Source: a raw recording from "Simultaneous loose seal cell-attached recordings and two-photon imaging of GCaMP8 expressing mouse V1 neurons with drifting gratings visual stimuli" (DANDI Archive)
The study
The authors test how quickly and sensitively several green calcium sensors (jGCaMP8s/m/f, jGCaMP7f, XCaMP-Gf) report action potentials in layer 2/3 neurons of mouse primary visual cortex, combining two-photon imaging with a loose-seal electrical recording of one neuron per field.

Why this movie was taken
It is one recording of many, not chosen for what it shows, and may be uneventful. A lightly anaesthetised male mouse expresses jGCaMP8m (AAV) in neurons; it brightens as calcium rises in cell bodies and neuropil. Logged depth 114 µm. Top: fluorescence, fixed contrast. Bottom: same field, dF/F against each pixel's 25th percentile, smoothed, black -12.8% to white +109.5%. The pipette-recorded pyramidal neuron lies about 45% from left, 55% from top of each panel. Pixels 0.42 µm. 240 frames, 0 to 59.69 s; each averages 30 raw frames (about 0.25 s), so fast changes are blurred. Motion-corrected by the authors; bleaching not corrected. Full-field gratings (1 Hz), about 2 s each, start at (s): 1.7 (270°), 5.7 (0°), 9.8 (270°), 13.9 (270°), 17.9 (135°), 22.0 (90°), 26.1 (180°), 30.1 (90°), 34.2 (45°), 38.2 (315°), 42.3 (0°), 46.4 (270°), 50.4 (0°), 54.5 (315°), 58.6 (135°).

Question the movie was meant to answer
Does fluorescence in cell bodies or neuropil change during the recording, where and when, and does any change relate to the gratings or the recorded neuron's firing?

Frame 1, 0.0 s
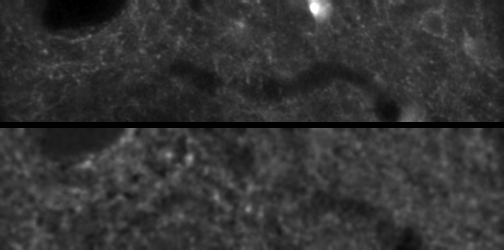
This is layer 2/3 of mouse visual cortex: a felt of axons, dendrites and synapses (the neuropil) with scattered cell bodies, fed by blood vessels. Neurons carry jGCaMP8m in their cytoplasm. Spikes open voltage-gated calcium channels, calcium binds the sensor and it brightens; synaptic input can also raise calcium in dendrites. The vessels lack sensor, so a large one at the upper left edge and a winding one across the middle look dark. One ring-shaped soma at upper right has a dim centre, as expected when the sensor stays out of the nucleus. The very bright body at the top edge probably expresses a lot of sensor or holds high calcium; brightness alone cannot say which.

Drifting gratings will test whether visual drive, passing through thalamus and local circuits, recruits these cells and the surrounding neuropil, and the pipette would tie calcium to spikes in one pyramidal neuron, which does not stand out here.

No grating has started yet. Most neuropil sits modestly above its own low reference level, with small brighter spots between the large vessel and the midline, possibly spontaneously active boutons or dendrites. Uncorrected bleaching could also raise early values, so this is not evidence of a field-wide response.

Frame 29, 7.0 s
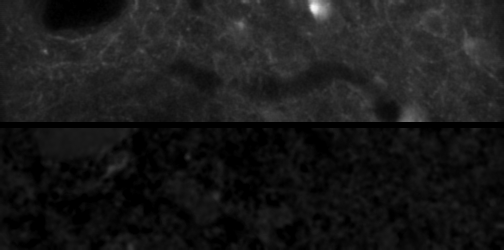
The neuropil became active several times, with individual neurons firing among and between these periods. Its calcium was mostly low by 1.0 s, reached about 20% at 2.0 s, 0.3 s after the 270° grating began, was back at reference at 3.0 s and at 23% by 3.5 s. It rose again at 4.2 s, after offset, sank below reference by 5.2 s, jumped briefly to 19% at 6.0 s, 0.3 s into the 0° grating, and was below reference again by 6.5 s. The rises after both onsets fit visual drive reaching many axons and dendrites; the rise at 4.2 s, without a grating, fits the spontaneous population activity common under light anaesthesia.

The recorded neuron fired five spikes at 0.7 s, before any grating, and its soma jumped to 43% at once, then decayed over about a second. Three more spikes at 3.9 s, just after offset, raised it to 52% at 4.0 s. A tapered neuron beside the large vessel loaded at 0.7 s too. At 2.0 s a long oblique process lit up near the lower edge, probably a dendrite.

The fall and rebound make bleaching a poor explanation for the raised starting signal.

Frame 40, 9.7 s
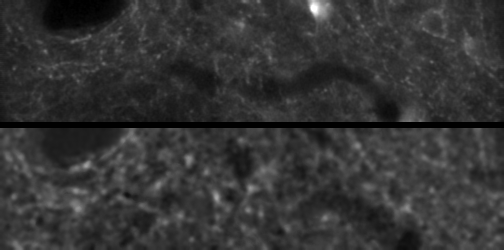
The network has become active again, largely in the gap between gratings. Calcium stayed low until 7.5 s, so the 0° grating's broad response was only its brief early rise, without sustained activity. Signal then flickered weakly, fell back at 9.0 s and spread across the neuropil at 14 to 15% by 9.5 to 9.7 s. The last frame may overlap the grating starting at 9.8 s, but the rise to 9.5 s cannot come from it. Spontaneous population activity or a delayed response to grating offset would fit.

A triangular structure with tapering processes, below the upper-right ring-shaped soma, brightened at 8.5 s, changed shape at 8.7 s and was gone by 9.2 s. It is probably part of a pyramidal cell or dendritic branch that briefly took in calcium after spiking. The recorded neuron's soma rose modestly at 8.7 s, when the pipette caught two spikes at 8.8 s; a single spike at 8.2 s left no visible rise, so this averaged signal can miss lone spikes.

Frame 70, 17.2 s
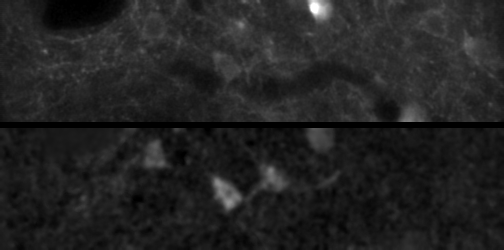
Several pyramidal neurons have now fired, while most neuropil is already quiet. The recorded neuron fired repeatedly: scattered spikes from 12.8 to 13.9 s, four at 15.6 s, late in the third 270° grating, and five at 16.9 s, a second after offset. Its soma jumped to 55% at 15.7 s, fell partly, then reached 75% at 17.0 s. At 17.2 s calcium is also high in a neighbour with a proximal process, a triangular soma near the large vessel and the bright top-edge cell. Somata clear calcium more slowly than thin processes, which could leave them glowing after a brief population burst.

The neuropil held 14 to 22% through most of the second 270° grating, having risen before it, and fell to reference at 12.0 s. During the third it sank to -4% at 15.0 s and recovered late. So the same direction does not give one fixed population response.

At 14.0 and 15.7 s, both within that grating, a long branched process crossing the field flashed together with a soma at the lower edge beside the winding vessel's dark end. The oblique process near the lower edge reappeared at 10.0, 14.5 and 15.5 s. The top-edge cell rose at 13.5 s, before onset.

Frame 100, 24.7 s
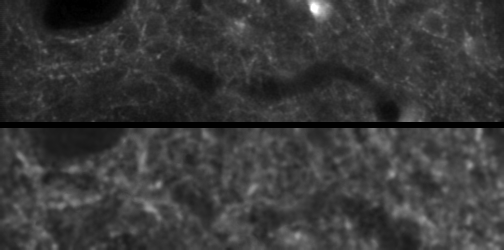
The network passes through further active and quiet periods while individual neurons fire again. The recorded neuron's calcium had cleared to about 10% by 17.7 s; four new spikes at 18.5 to 18.7 s, 0.6 s into the 135° grating, then reloaded it to 42%. This was a fresh burst after onset, so the grating may have contributed. The central soma above it and the tapered neuron beside the large vessel had already loaded at 18.2 s, 0.3 s after onset. Most signal is near reference by 19.7 s, with the grating still on.

At 20.5 s, between gratings, the central soma filled with its dendrites, as did part of the cell beside the winding vessel, while neuropil briefly rose to 16%. By 21.0 s only faint somata remained, as expected if thin processes clear faster. This was spontaneous firing or a late offset response.

During the 90° grating neuropil reached 16 to 21% at 22.5 to 23.0 s, and the oblique process near the lower edge lit up again at 22.5 and 23.7 s beside a soma-like body, probably its parent. All its flashes so far fell within 270° or 90° gratings, which share an orientation. Neuropil was silent by 24.0 s and broadly high again at 24.7 s, after offset.

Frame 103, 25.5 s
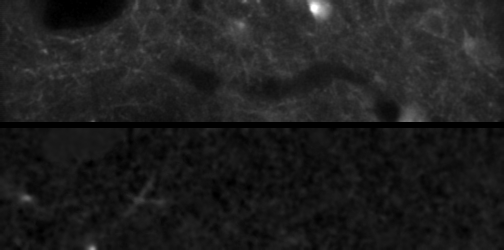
The population burst ends within about a second, and the network falls silent before the next grating. Neuropil calcium drops steeply by 25.0 s and is at or below reference almost everywhere by 25.5 s. Synchronous loss of spiking and synaptic input would let pumps and exchangers clear calcium from these thin axons and dendrites, and jGCaMP8m is fast enough to follow. The peak and collapse both fall after grating offset, which fits a spontaneous active-to-quiet switch, though a delayed offset response remains possible.

A few structures below the large vessel run against this trend. By 25.0 s a compact body at far left with a process, a straight oblique process and a spot at the lower edge have brightened while their surroundings fall; remnants persist at 25.5 s. They are probably dendrites or axons of a few late-firing cells, or local dendritic calcium events, although a small focus shift could alter which segments show. The recorded neuron does not stand out.

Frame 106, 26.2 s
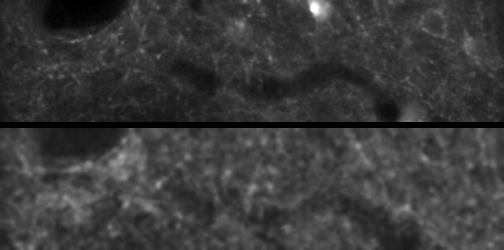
The network re-enters an active state, and the rise begins before the 180° grating at 26.1 s. Neuropil calcium lifts from -3 to 7% by 25.7 s, reaches 15% across most of the field at 26.0 s and 21% at 26.2 s, most beside the large vessel. A spontaneous return of shared synaptic input and spiking probably starts it; the grating could add only to the last part. Somata do not all follow: the top-edge cell and the site of the cell beside the winding vessel stay well below the neuropil's gain, arguing against a uniform brightness change. A ring-shaped soma beside the large vessel emerges at 26.0 s, then blends into the brighter neuropil. The recorded neuron does not stand out and fires no spikes here.

The oblique process, far-left body and lower-edge spot persist at 25.7 s, then vanish by 26.0 s as other fibres and puncta brighten. Their late calcium has probably cleared, or is hidden by the rising neuropil around them. A calcium-independent bright punctum near the large vessel keeps its contrast through the switch, so tissue movement in depth is not needed to explain the rise.

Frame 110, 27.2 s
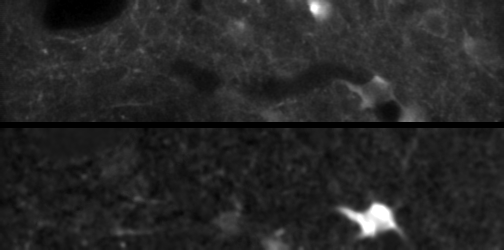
A single neuron beside the winding vessel has probably fired a burst while the network around it falls silent. Its soma and several thick processes load with calcium between 26.7 and 27.0 s, rising from near reference to about 100%, and stay bright at 27.2 s. A thin Y-shaped branch nearby, perhaps its dendrite, already fades by then, as expected if thin processes clear calcium faster. So abrupt a rise suits spiking better than a slower perivascular astrocyte signal. It is not the triangular structure seen at 8.5 s, which lay about 25 µm away. The vessel's dark end stays in place beneath it, so this is not simply tissue moving into view.

The neuropil declines from 16% at 26.5 s to near reference by 27.0 s, though the 180° grating should still be on, so its activity does not last as long as the stimulus. Against that decline, a soma at the lower edge fills along an oblique dendrite, and a curved far-left process, a streak between them and fibres beside the large vessel also peak at 26.7 s, then fade. These are mostly different structures from those that outlasted the activity at 25.0 s. The recorded neuron fired two spikes at 26.6 to 26.8 s, yet its soma rose only a few percent above the neuropil. One trial cannot tie any of these bursts to the grating.

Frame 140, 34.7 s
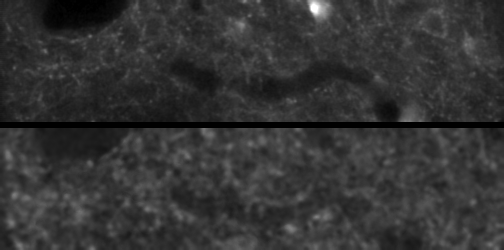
Individual neurons fire in separate episodes around several population cycles. By 28.5 s, about 0.4 s after the 180° grating ends, calcium has mostly cleared from the neuron beside the winding vessel, and the ring-shaped soma near the large vessel peaks at 74% with processes on both sides. The recorded neuron then fires its largest burst: two spikes at 28.3 s and six at 28.6 s lift its soma to 71% at 28.7 s and it clears by 29.2 s. With no grating on, this burst is spontaneous or a late offset response. The top-edge cell is raised too.

The network is quiet from 29.2 to 30.5 s. During the 90° grating a far-left process lights up at 31.0 s, neuropil reaches 17% at 31.5 s, and the oblique process with its lower-edge body peaks at 31.7 s, as in the earlier 90° trial. By 32.2 s almost everything is below reference, yet neuropil rises just as high at 33.0 s without a grating. The neuron beside the winding vessel loads again at 33.5 s, between gratings and in quiet neuropil, which favours spontaneous firing. Its calcium is gone by 34.7 s, when neuropil stands at 15% after rising from the start of the 45° grating. Visual drive could contribute, but similar rises occur without it.

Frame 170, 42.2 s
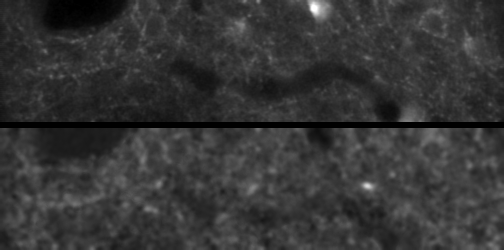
Neurons take turns loading with calcium through further active and quiet periods. Late in the 45° grating, at 36.0 to 36.2 s, the central soma above the recorded neuron fills along with its descending process, and at 36.2 s the cell beside the winding vessel loads to about 85%, with a compact body near the top-edge cell. The far right soma follows at 37.0 s, reaching 77% as the neuropil falls silent. Such staggered activity suggests each cell fired its own burst.

At 38.5 s, 0.3 s into the 315° grating, the central soma loads again together with the tapered neuron beside the large vessel. Both also loaded 0.3 s into the 135° grating, which shares this orientation, so orientation-tuned visual drive is plausible; the central soma's firing at 20.5 s without a grating shows it is not the only cause. Neuropil reaches 18% at 38.7 s, the ring-shaped soma peaks at 39.2 s, and neuropil tops 26% at 40.0 s before falling to 4% at 40.7 s. The top-edge cell stays low, so it does not simply follow the network.

The recorded neuron fires four spikes at 40.3 s, just after offset, and its soma rises to 32% at 40.5 s; its single spike at 36.1 s leaves no visible rise. At 42.2 s a compact spot above the winding vessel, perhaps a dendrite segment, brightens in active neuropil.

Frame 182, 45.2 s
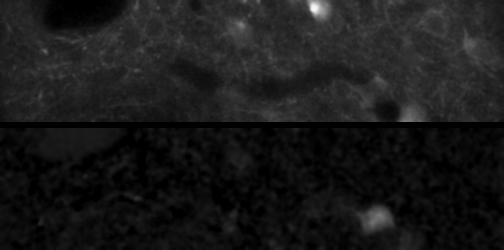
At least three neurons load with calcium around the second 0° grating, two of them in repeated bursts. The tapered cell beside the large vessel peaks near 95 to 100% at 42.7 to 43.0 s, 0.4 s after onset, falls to 37% at 43.2 s, and peaks again at 44.0 s. The lower-edge soma fills along its oblique dendrite at 43.2 s but is nearly clear by 44.2 s, probably one short burst. The neuron beside the winding vessel loads at 43.2 s, fades by 44.0 s, then loads more strongly at 44.5 s, just after offset, and is fading at 45.2 s. The recorded neuron fires two spikes at 43.0 s and one at 43.4 s, with only a small rise of its soma.

The tapered cell also loaded early in the first 0° trial, weakly, so visual drive of this neuron is plausible. Neuropil was already raised at 42.2 s, so its activity cannot be credited to this grating alone.

Neuropil then alternates, high at 43.0 and 43.7 s, low at 43.2 and 44.2 s, and is silent by 45.2 s. The tapered cell shows a sharp thin process when freshly loaded and a blurred body as it fades, as expected if the process clears first and leaves a soma lying slightly out of the plane. Vessel positions and a steady bright punctum hold, so movement in depth is not required.

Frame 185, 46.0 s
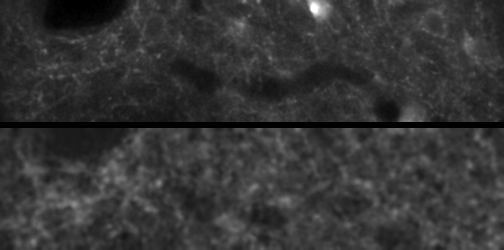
The network re-enters an active state before the next 270° grating, which starts at 46.4 s. Neuropil calcium lifts from -8 to 2% by 45.5 s, jumps across the field to 12% by 45.7 s and reaches 16% at 46.0 s, most in the fibres and puncta beside and below the large vessel. The 0° grating ended more than a second earlier, so a spontaneous return of shared synaptic input and spiking is the likeliest cause.

The neuron beside the winding vessel goes the other way: it dims at 45.5 s and is almost lost in the active neuropil by 45.7 s. Calcium clearance after its last burst explains this, and the opposite change shows that the neuropil rise is not a uniform brightening. A steady bright punctum near the large vessel keeps its contrast while the puncta around it brighten, so those probably report calcium in boutons and dendrites rather than a change of focus.

The recorded neuron fires no spikes here and does not stand out.

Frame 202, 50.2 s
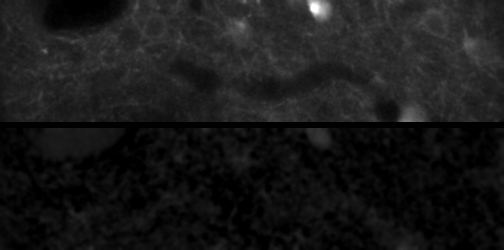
The network passes through two active periods and then falls silent before the next 0° grating. After a brief dip at 46.5 s, neuropil calcium reaches a field-wide 32% at 47.0 s, 0.6 s into the 270° grating, but falls to 3% by 47.7 s with the grating still on. It climbs again from 48.0 s, before offset, peaks at 30% at 48.5 s, and is below reference almost everywhere by 50.2 s. The grating may boost the first peak, but activity had already returned before onset, and two peaks 1.5 s apart suggest an internal cycle running through it rather than sustained drive.

Neurons load one after another, probably in separate spike bursts. At 46.5 s the long branched process flashes again together with the soma beside the winding vessel's dark end, as it did at 14.0 and 15.7 s, so it is probably that cell's dendrite. The lower-edge soma follows at 47.2 s, the cell beside the winding vessel at 47.5 s, the far-left process and a branched dendrite below the large vessel at 48.0 s, and the ring-shaped soma at 48.7 s. The top-edge cell stays raised through 50.2 s, probably from slower clearance or continued firing. The recorded neuron fires no spikes here.

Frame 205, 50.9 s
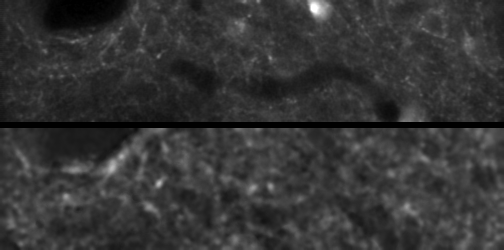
The network switches back into an active state as the third 0° grating begins at 50.4 s. Neuropil calcium is still at its floor in the 50.4 s sample, reaches 10% across the field by 50.7 s and 16% by 50.9 s, so this rise, unlike those near 26 and 46 s, is first seen after onset. Visual drive arriving through thalamus and local circuits would fit. The first 0° grating also brought a rise within 0.3 s of onset, though it was brief, and in ten of the twelve earlier trials neuropil was higher during the grating than just before it. Since earlier rises had a similar speed and spread without a grating, a chance spontaneous switch still cannot be excluded in a single trial.

The strongest gain is a streak along the large vessel's wall, where the tapered neuron lies. It is probably starting to load, as it also did early in the second 0° grating. Puncta brighten around a steady bright one that does not change, so the rise needs no shift in focus.

No other soma clearly loads. The top-edge cell's excess fades by 50.7 s, probably through calcium clearance, and the recorded neuron fires no spikes.

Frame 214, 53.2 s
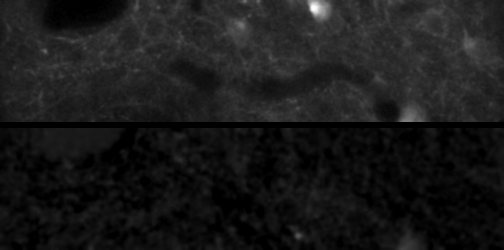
The network's active period ends during the third 0° grating, and individual cells outlast it. The tapered neuron beside the large vessel peaks at 51.2 s at nearly 90%, probably after a spike burst, and fades through 51.9 s. It has now loaded during all three 0° gratings, weakly in the first, so visual drive is a credible cause.

As neuropil calcium falls at 51.7 s, a long, smooth process with a short side branch lights up across more than half the field, and is nearly gone by 52.4 s. Calcium appearing along its whole length within one sample suits spikes spreading through a dendrite. A soma at the lower edge, beside the winding vessel's dark end, jumps in the same sample but clears more slowly. The two also flashed together at 2.5, 14.0, 15.7 and 46.5 s, so the process is probably this cell's dendrite, although their junction lies outside the field. It crosses the recorded neuron's location, but that neuron fires no spikes here and its soma stays quiet.

Neuropil is near reference by 52.2 s and silent by 53.2 s, so activity was not sustained throughout the grating.

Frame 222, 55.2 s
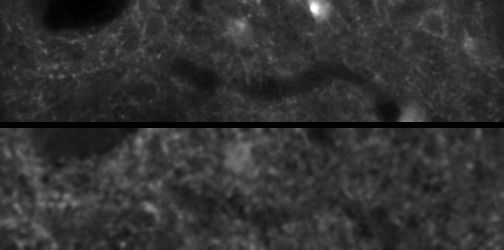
One neuron fires alone, then leads the network back on. In silent neuropil at 53.9 s, 0.6 s before the 315° grating, the central soma above the recorded neuron's site loads along with its descending process, probably after a short spike burst. It dims by 54.2 s and is nearly clear by 54.4 s. Small spots near the large vessel, perhaps boutons or dendrites, appear with it and vanish even faster.

At 54.7 s, 0.2 s after onset, the same soma reloads together with the tapered neuron beside the large vessel, while neuropil is still at 1%. Neuropil then rises to 11% at 54.9 s and 13% at 55.2 s as the soma declines. The first 315° and 135° gratings brought the same pair of neurons up within 0.3 s of onset, again at or before the main neuropil rise. That repetition makes an orientation-selective visual response the likeliest reading, with the burst at 53.9 s showing that the central cell also fires spontaneously.

The lower-edge soma beside the winding vessel's dark end still glows faintly from its earlier burst and is lost as the neuropil brightens. The recorded neuron fires no spikes.

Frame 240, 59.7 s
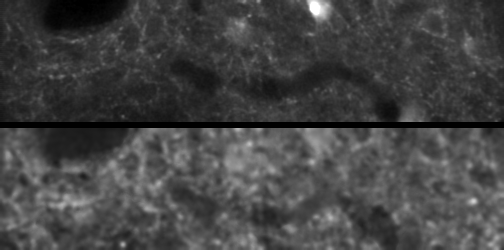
The network stays active through the 315° grating and does not fall silent again, then strengthens as the final 135° grating begins. Neuropil calcium climbs from 55.2 s to 27% at 56.4 s, near grating offset, eases to 12% at 57.7 s and rises to 29% by 59.4 s, the longest active stretch of the recording.

The recorded neuron fires three spikes at 56.3 s, late in the grating, and its soma reaches 47% at 56.4 s, about 20 points above the neuropil. At 55.7 s the long branched process and the soma beside the winding vessel's dark end flash together once more. A curved fibre or soma rim below the large vessel and a short process entering from the top edge are loaded at 56.7 s; both have cleared by 57.4 s, as expected after brief firing.

At 58.9 s, 0.3 s after onset, the central soma loads again as neuropil rises, and by 59.7 s the top-edge cell has risen too. The central soma has now loaded within 0.4 s of all four 135° and 315° onsets, which share an orientation, so it is probably orientation-tuned, although it also fired at other times.

Overall, spontaneous cycling dominates, with a modest visual response on top of it. The recorded neuron's calcium follows its spikes, but its firing shows no consistent relation to the gratings.

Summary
In layer 2/3, spikes and synaptic input admit calcium into somata, dendrites and axons, jGCaMP8m brightens, and clearance dims it again. Over the minute, neuropil calcium switched between field-wide active periods (peaks of 20 to 32%, for instance at 3.5, 11.0, 24.7, 47.0, 48.5 and 56.4 s) and near-silence (7.0, 17.5, 25.5, 45.2, 50.2 and 54.2 s), often within half a second. Shared synaptic input turning on and off, as is common under light anaesthesia, probably drives this. In mouse V1, neuropil fluctuations are coherent over at least 200 µm and more so under light anaesthesia than in quiet wakefulness (PMC5519560).

Individual neurons loaded in separate episodes, probably spike bursts: the cell beside the winding vessel at 27.0, 33.5, 36.2, 43.2 and 44.5 s, the ring-shaped soma near the large vessel at 28.5 and 39.2 s, and the central soma at 18.2, 20.5, 36.2, 38.7, 53.9, 54.7 and 58.9 s. Thin processes usually cleared before somata. Some cells rose while the neuropil fell, so these were not uniform brightness changes.

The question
Largely answered. Calcium changes in both neuropil and cell bodies. Neuropil cycles without gratings (rises at 4.2, 20.5, 24.7, 33.0 and 45.7 s), but a modest visual response rides on top: averaged over trials it goes from about 5% before onset to 15% half a second after, and 13 of 15 trials rose. Shifting the stimulus times rarely gives so large an effect (about 1 in 250). Two other recordings, one from this mouse, show larger onset responses. Single trials remain ambiguous, and the four 270° trials differed.

The recorded neuron's soma follows its spikes. All eight bursts of three or more (0.7, 3.9, 15.6, 16.9, 18.6, 28.6, 40.3 and 56.3 s) raised it 20 to 66 points above the neuropil within about 0.3 s; pairs gave small or moderate rises, and isolated spikes at 8.2 and 36.1 s gave none visible. It fired 21 spikes during gratings (0.7 per second) and 33 outside (1.1 per second), so no drive by gratings is evident.

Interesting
1. Some neurons look orientation-tuned. The central soma loaded within 0.4 s of all four 135° and 315° onsets, though also at other times. An oblique process near the lower edge, with its adjoining body, lit up in all six 270° and 90° trials, in none of the other nine, and not between gratings until one signal lingering at 48.5 s, as the grating ended. Confidence is moderate: the pattern is unlikely by chance for either alone, but several structures were compared. Many randomised trials with blanks would test it. Orientation selectivity is known to survive anaesthesia in this area (PMC4338011).

2. Puncta look sharper in active periods, which could suggest movement in depth. A bright, steady punctum kept its contrast within 1% between active and quiet states, and the positions of the vessels that could be measured cleanly barely changed. The puncta probably brighten because their calcium rises. Small focus shifts are not excluded; a calcium-insensitive red marker would settle it.

3. A long, branched process flashed six times (2.5, 14.0, 15.7, 46.5, 51.7 and 55.7 s), each time with an abrupt rise in one soma beside the winding vessel's dark end. It is probably that cell's dendrite carrying back-propagating spikes. Confidence is moderate, because the junction lies outside the field. Volumetric imaging at full frame rate could trace it and show the direction of spread.

